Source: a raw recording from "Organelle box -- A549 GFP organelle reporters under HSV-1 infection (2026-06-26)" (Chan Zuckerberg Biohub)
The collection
Live A549 human lung adenocarcinoma cells, each well carrying one GFP-tagged organelle marker, are left uninfected or given mCherry-tagged herpes simplex virus 1 at MOI 3 and filmed on a spinning-disk confocal. It is an organelle-reporter survey; this field was not chosen for what it shows.

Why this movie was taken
It is one of 32 infected fields (wells B1, C1) with the NPM1 marker; 9 uninfected fields (well A1) are the control. Four panels of one field: top left, GFP-NPM1 (nucleolus marker), maximum projection that may not span the cells' whole depth; top right, label-free phase reconstructed from brightfield, one plane; bottom left, the virus's mCherry, which fills infected cells, one plane; bottom right, Hoechst (DNA), one plane. Seven frames, at 0, 3, 6, 9, 12, 15 and 18 h after virus was added; 0.352 µm per pixel. Contrast is fixed across the set, gamma 0.7; the brightest parts can saturate. Bleaching, drift and focus are uncorrected. Cells can move, divide or detach unseen between frames.

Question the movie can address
Do the NPM1 signal, the DNA stain, cell shape and the viral mCherry signal change over 18 h after virus addition, and if so when and in which cells?

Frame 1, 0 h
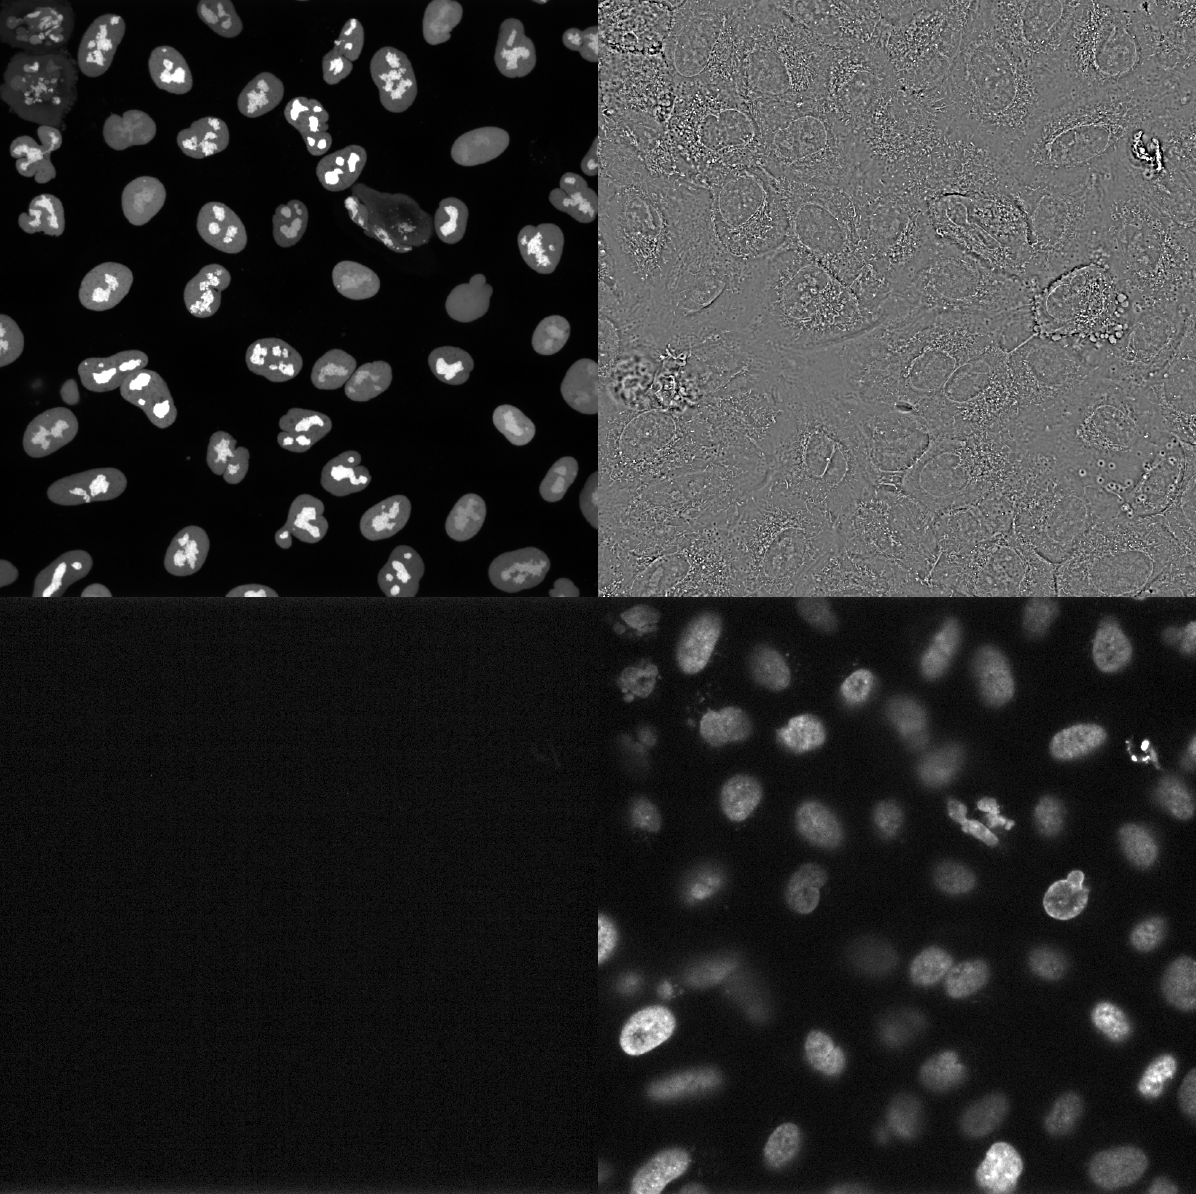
These A549 lung carcinoma cells are in the state the virus will meet: nuclei are organised around active-looking nucleoli, and no viral gene product is visible yet. NPM1 concentrates in the granular outer region of nucleoli, where ribosomal subunits mature, and exchanges with a dilute nucleoplasmic pool. Here, most nuclei hold one to several irregular, intense NPM1 bodies over a fainter nucleoplasm, as expected when rRNA synthesis is under way. HSV-1 delivers its DNA to the nucleus and builds replication compartments there; in other work these push host chromatin outward and NPM1 leaves nucleoli. The experiment asks whether and when that happens here.

The mCherry panel is at background, consistent with no time for viral expression. The population is already uneven: several nuclei have weak nucleoli or nearly uniform NPM1, and some are lobed. A few cells carry NPM1 through the cell body and along clumped DNA; these are probably mitotic, some perhaps abnormally, because NPM1 disperses and coats chromosomes when nucleoli disassemble. One rounded, blebbing cell has diffuse NPM1 and Hoechst concentrated at its nuclear rim, so it is probably stressed or dying. Such cells mean that NPM1 dispersal or chromatin rearrangement alone cannot identify infection; it must be read alongside mCherry.

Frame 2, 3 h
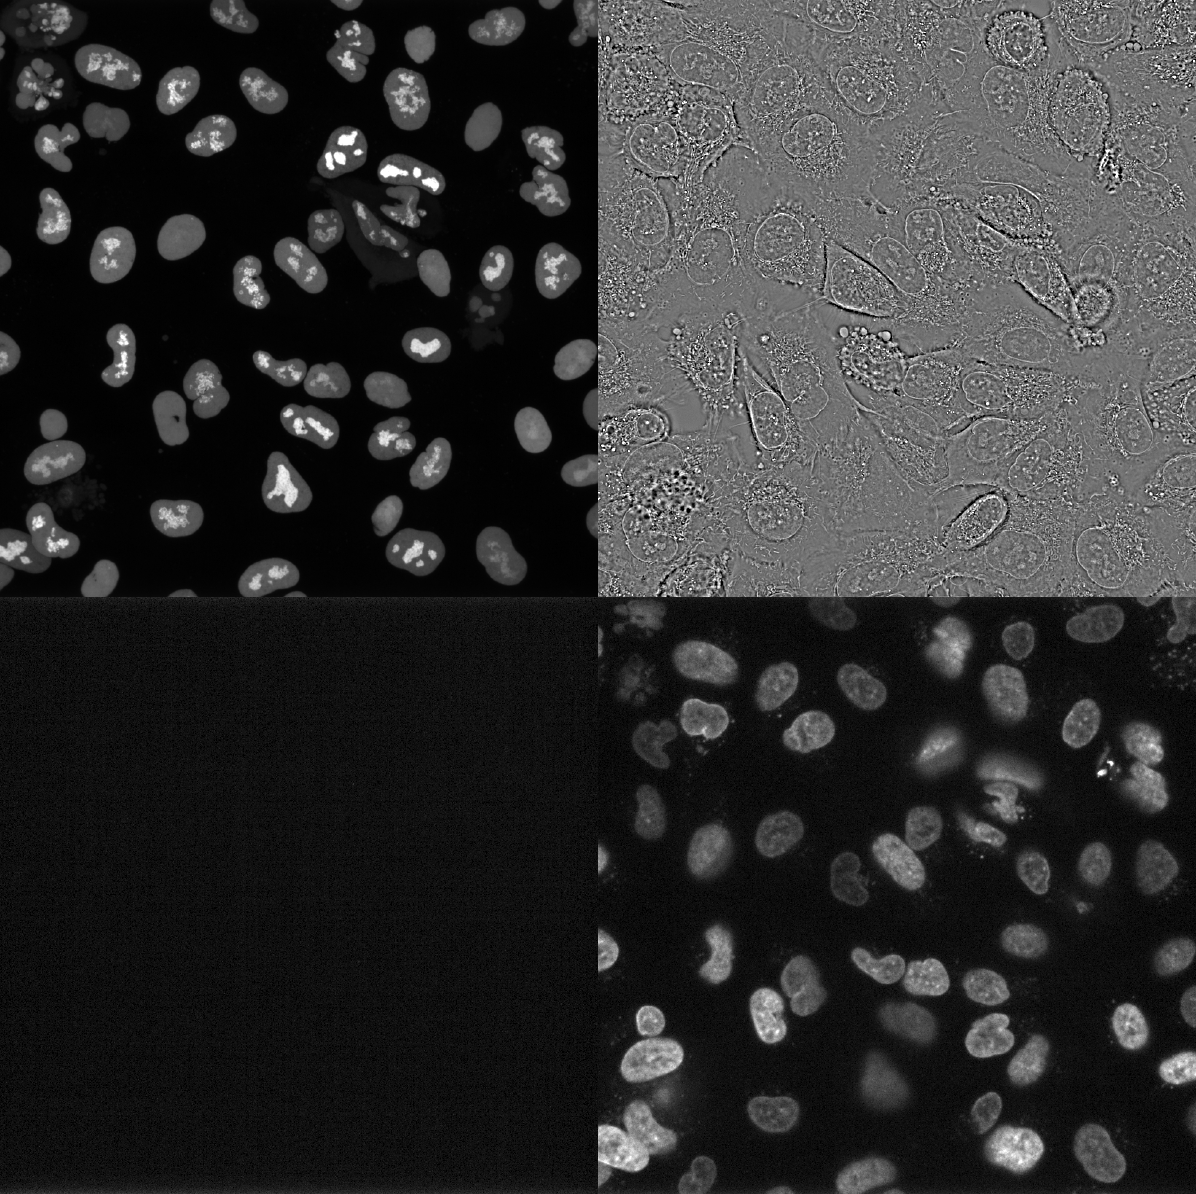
Many nucleoli are loosening before viral reporter expression is detectable. Where most nuclei held dense NPM1 bodies at 0 h, more now carry dimmer, granular clusters, and several show almost uniform NPM1; a few neighbours keep compact, intense nucleoli, so the response is uneven. Uninfected fields keep dense nucleoli at this time under the same stain and fixed display contrast, which argues against bleaching or Hoechst as the main cause. Viral early proteins acting on nucleoli could explain it: the HSV-1 protein UL24 alone can relocate NPM1 [PMC3019417]. With mCherry still at background, the infected cells cannot be picked out individually, and a few near-uniform nuclei also occur without virus.

Hoechst edges stand out in a few nuclei, partly through better focus than at 0 h, but interiors are not clearly emptied, so there is no firm evidence yet of large replication compartments. Where a cell had clumped DNA, two cells with misshapen nuclei and faint cytoplasmic NPM1 now lie side by side, probably daughters of an abnormal division. The blebbing cell's fate is unresolved: near its former position are a retracting cell with a smooth, uniformly NPM1-labelled nucleus and a rounded cell with dim NPM1 fragments and little DNA stain. Either could be it; the second may be dying or lifted out of the imaged plane.

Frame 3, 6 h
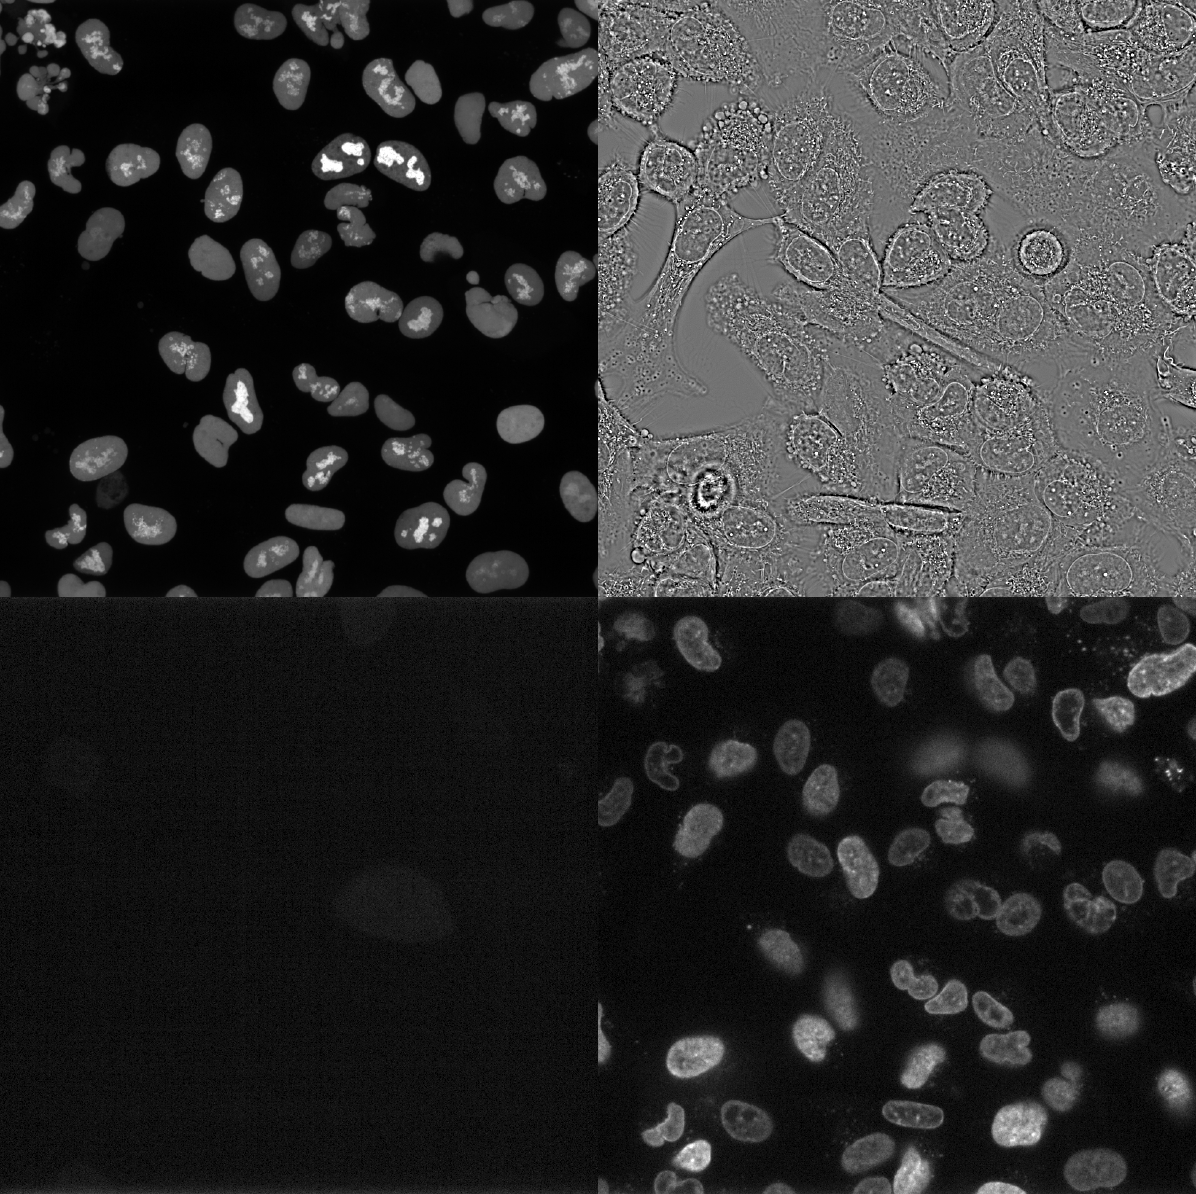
Viral gene expression has become detectable, but only just and in a few cells. A faint mCherry signal fills one broad cell area in mid-field and a few others. One lies over a rounded cell with a lobed nucleus, granular NPM1 and a Hoechst rim; the broad area overlaps two nuclei, one granular with hollow Hoechst lobes, the other with a compact nucleolus.

Chromatin is now withdrawing from the interior of several nuclei towards the rim, probably as replication compartments expand. Some have nearly uniform NPM1 yet no detectable mCherry, so the reporter may lag behind nuclear remodelling; stress remains possible. Other nuclei, including an adjacent pair, keep intense, compact nucleoli, suggesting later or no infection.

Some cells are rounding or retracting, opening gaps in the layer, as weakened adhesion would allow. The two misshapen probable daughters have lost their cytoplasmic NPM1, fitting nuclear re-import after mitosis.

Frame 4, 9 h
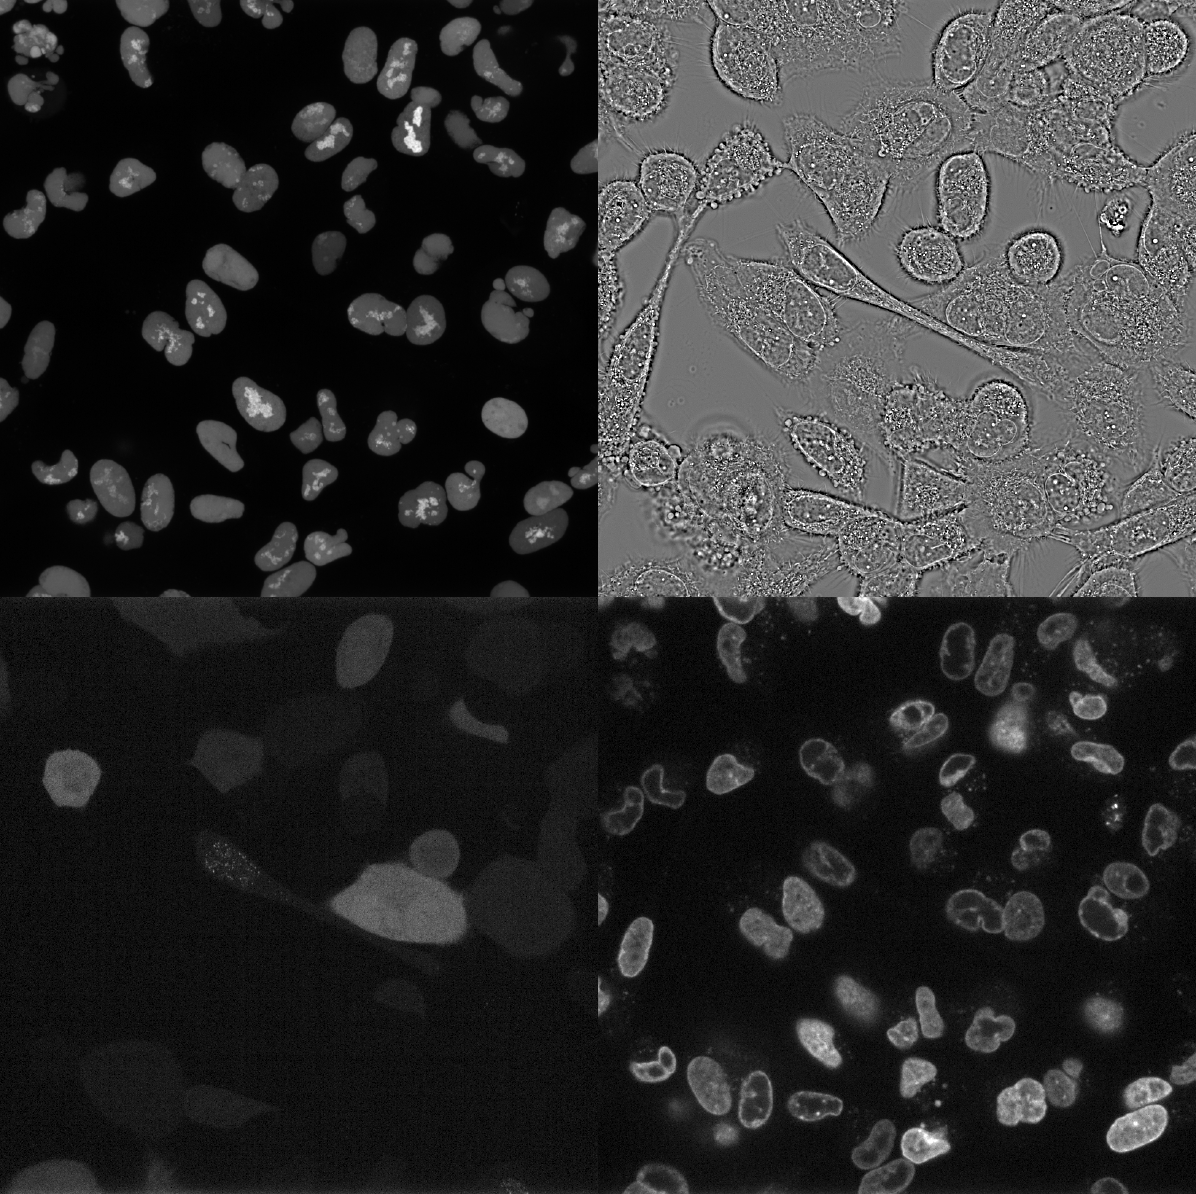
Infection has moved into widespread viral expression, and nuclear remodelling deepens in several of the cells expressing most strongly. The mid-field area that was faint at 6 h now has the brightest mCherry, and dimmer signal has appeared in many other cells, so that about a quarter of nuclei lie in mCherry above background. A rounded neighbour of the blebbing cells near the upper edge of the gap links the events most clearly: faintly mCherry-positive at 6 h with granular NPM1, it is now bright, its NPM1 almost uniform and its chromatin reduced to a rim, as expanding replication compartments would produce.

Expression and nucleolar dispersal are not tightly coupled. The brightest area still contains two nuclei with branched NPM1 clusters, whereas one uniformly NPM1-labelled nucleus shows no mCherry. Several compact nucleoli have also fragmented without detectable reporter; uninfected cells keep theirs at this time, so early infection is the more likely cause. At least one intense nucleolus persists.

More cells have rounded or drawn into spindles, widening the gaps, probably as virus-altered cytoskeleton and adhesion weaken; uninfected layers fill their gaps over the same hours. One spindle cell has weak diffuse mCherry plus brighter puncta, whose origin is unclear.

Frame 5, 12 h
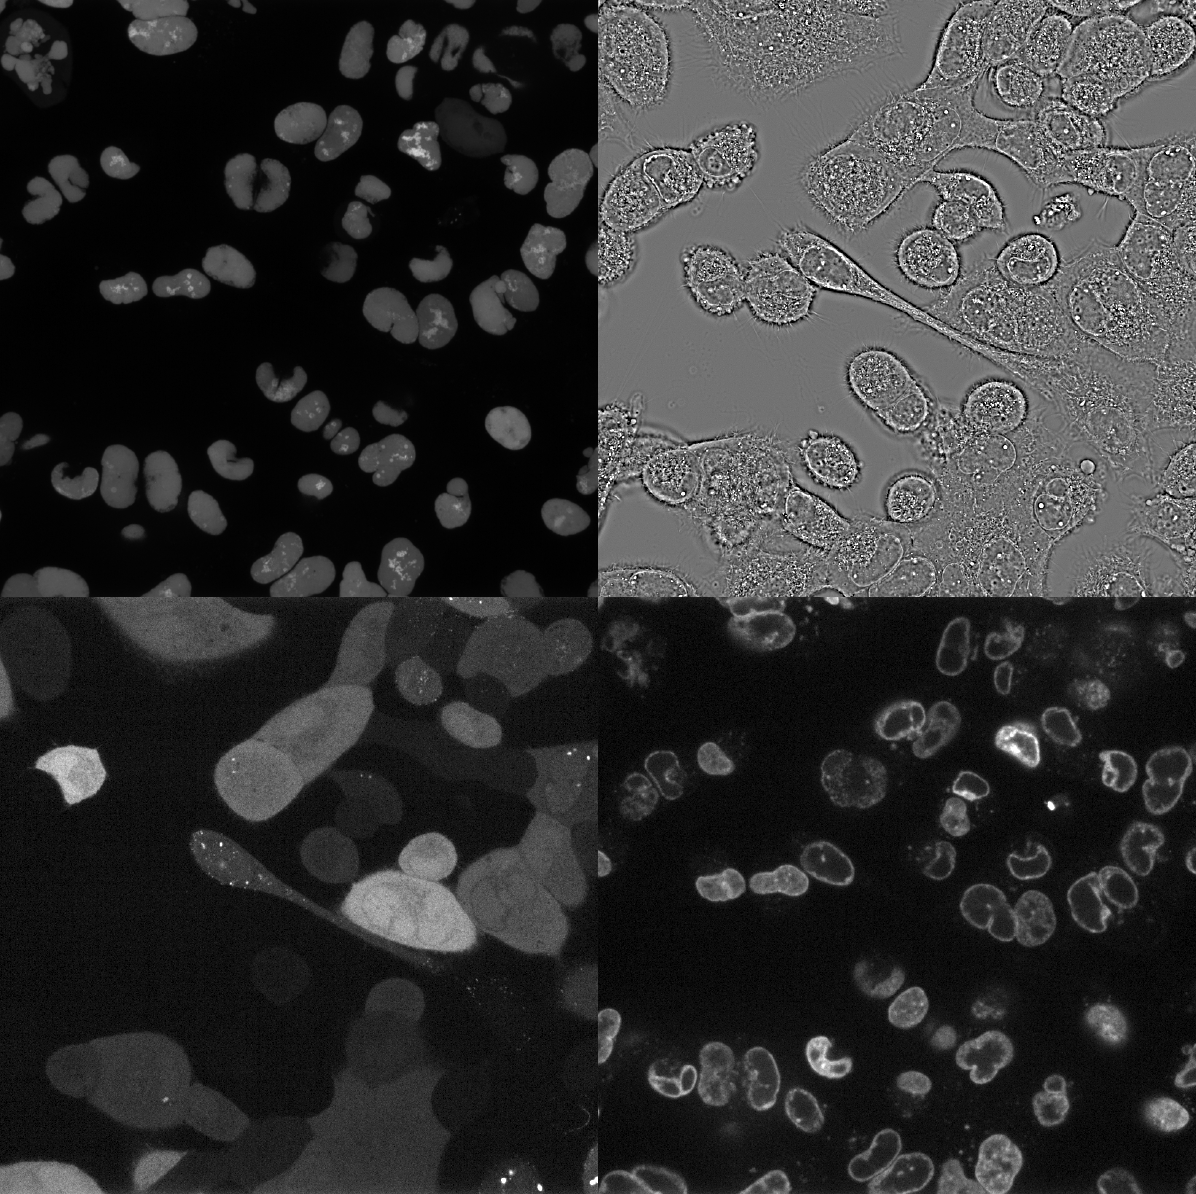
Viral expression has spread to most cells and is strengthening in those already positive, while NPM1 loses much of its remaining nucleolar organisation. About two thirds of nuclei now lie in mCherry-positive cells, but intensities still differ widely, so infection is not synchronous. The spindle cell, which had near-uniform NPM1 and only weak diffuse and punctate mCherry at 9 h, has brightened throughout, supporting a reporter that lags nuclear change.

Nuclear confinement of NPM1 has begun to fail. One mCherry-positive cell in the crowded part of the layer, whose NPM1 was nuclear at 6 h, now holds it dimly throughout its body around a Hoechst-rimmed nucleus. The ring-shaped DNA argues against mitosis; a leaky envelope or impaired import is more likely.

Many nuclei now show Hoechst as a thin rim, and several have become C-shaped or deeply notched, with NPM1 missing from the notch. Probably cytoplasm is indenting the nucleus, although replication compartments excluding NPM1 could contribute in some. One nucleus with intense NPM1 clusters at 9 h is now scooped out with few remaining.

Coupling remains loose: one nucleus in the brightest area still has branched clusters while its partner has almost none, so nuclei sharing one mCherry-filled area change at different rates. Two spread cells beside the spindle cell have rounded up while keeping NPM1 clusters and no detectable mCherry, so rounding can precede the reporter, or reflect stress.

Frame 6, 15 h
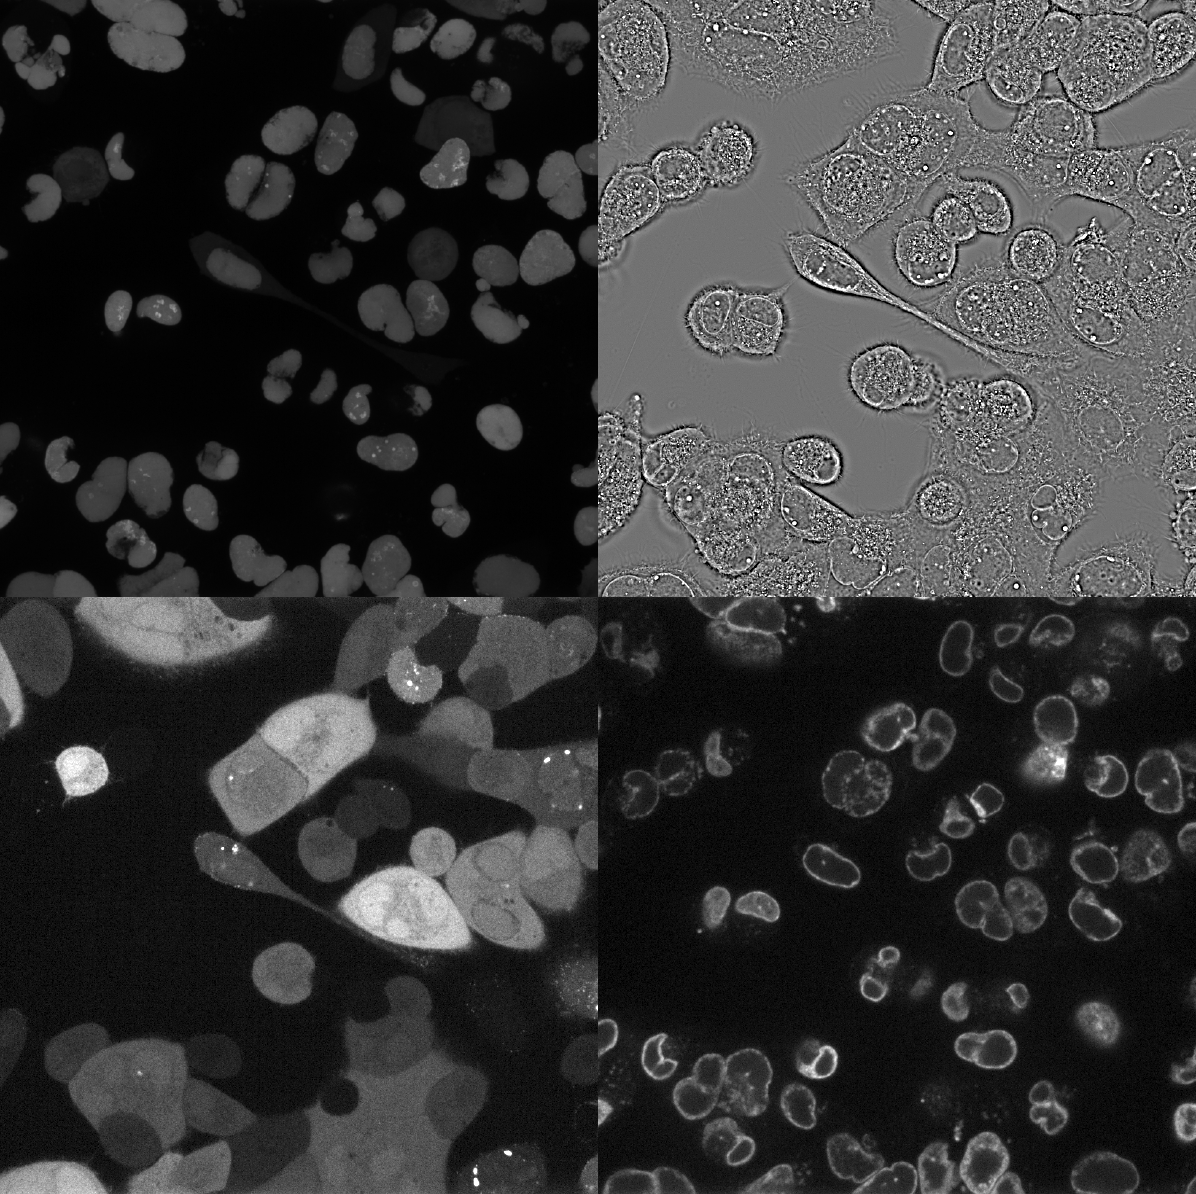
More heavily remodelled cells have now lost nuclear confinement of NPM1, joining the one that had done so by 12 h. In the strongly mCherry-positive cell isolated at the layer's edge, and in the bright rounded cell beside the brightest area, NPM1 was confined to notched nuclei at 12 h but now spreads dimly through the cell body. The spindle cell keeps a brighter nucleus with faint NPM1 extending into its tail. Hoechst-rimmed nuclei remain and mCherry is retained, arguing against mitosis or complete lysis. Probably the nuclear envelope has become leaky, as in other work where HSV-1 damages nuclear pores and envelope [PMC6584977]; impaired import is an alternative. The edge cell is among the brightest of all and the spindle cell is modest, so escape does not simply track reporter level.

Nucleoli dissolve further: most branched clusters have shrunk to a few small spots, although one nucleus in the brightest area keeps a thinned, branched one. Expression rises unevenly, one cell of an adjoining pair far outpacing its partner. In that cell and the brightest area, mCherry is becoming modestly stronger in nuclei than in cytoplasm. Low in the layer, one even sheet of mCherry without visible internal boundaries now encloses several nuclei, so these cells have probably fused, although a pre-existing multinucleate cell is possible. The two rounded cells near the spindle cell still lack mCherry, retaining NPM1 spots and Hoechst-filled nuclei, so they are probably uninfected or delayed.

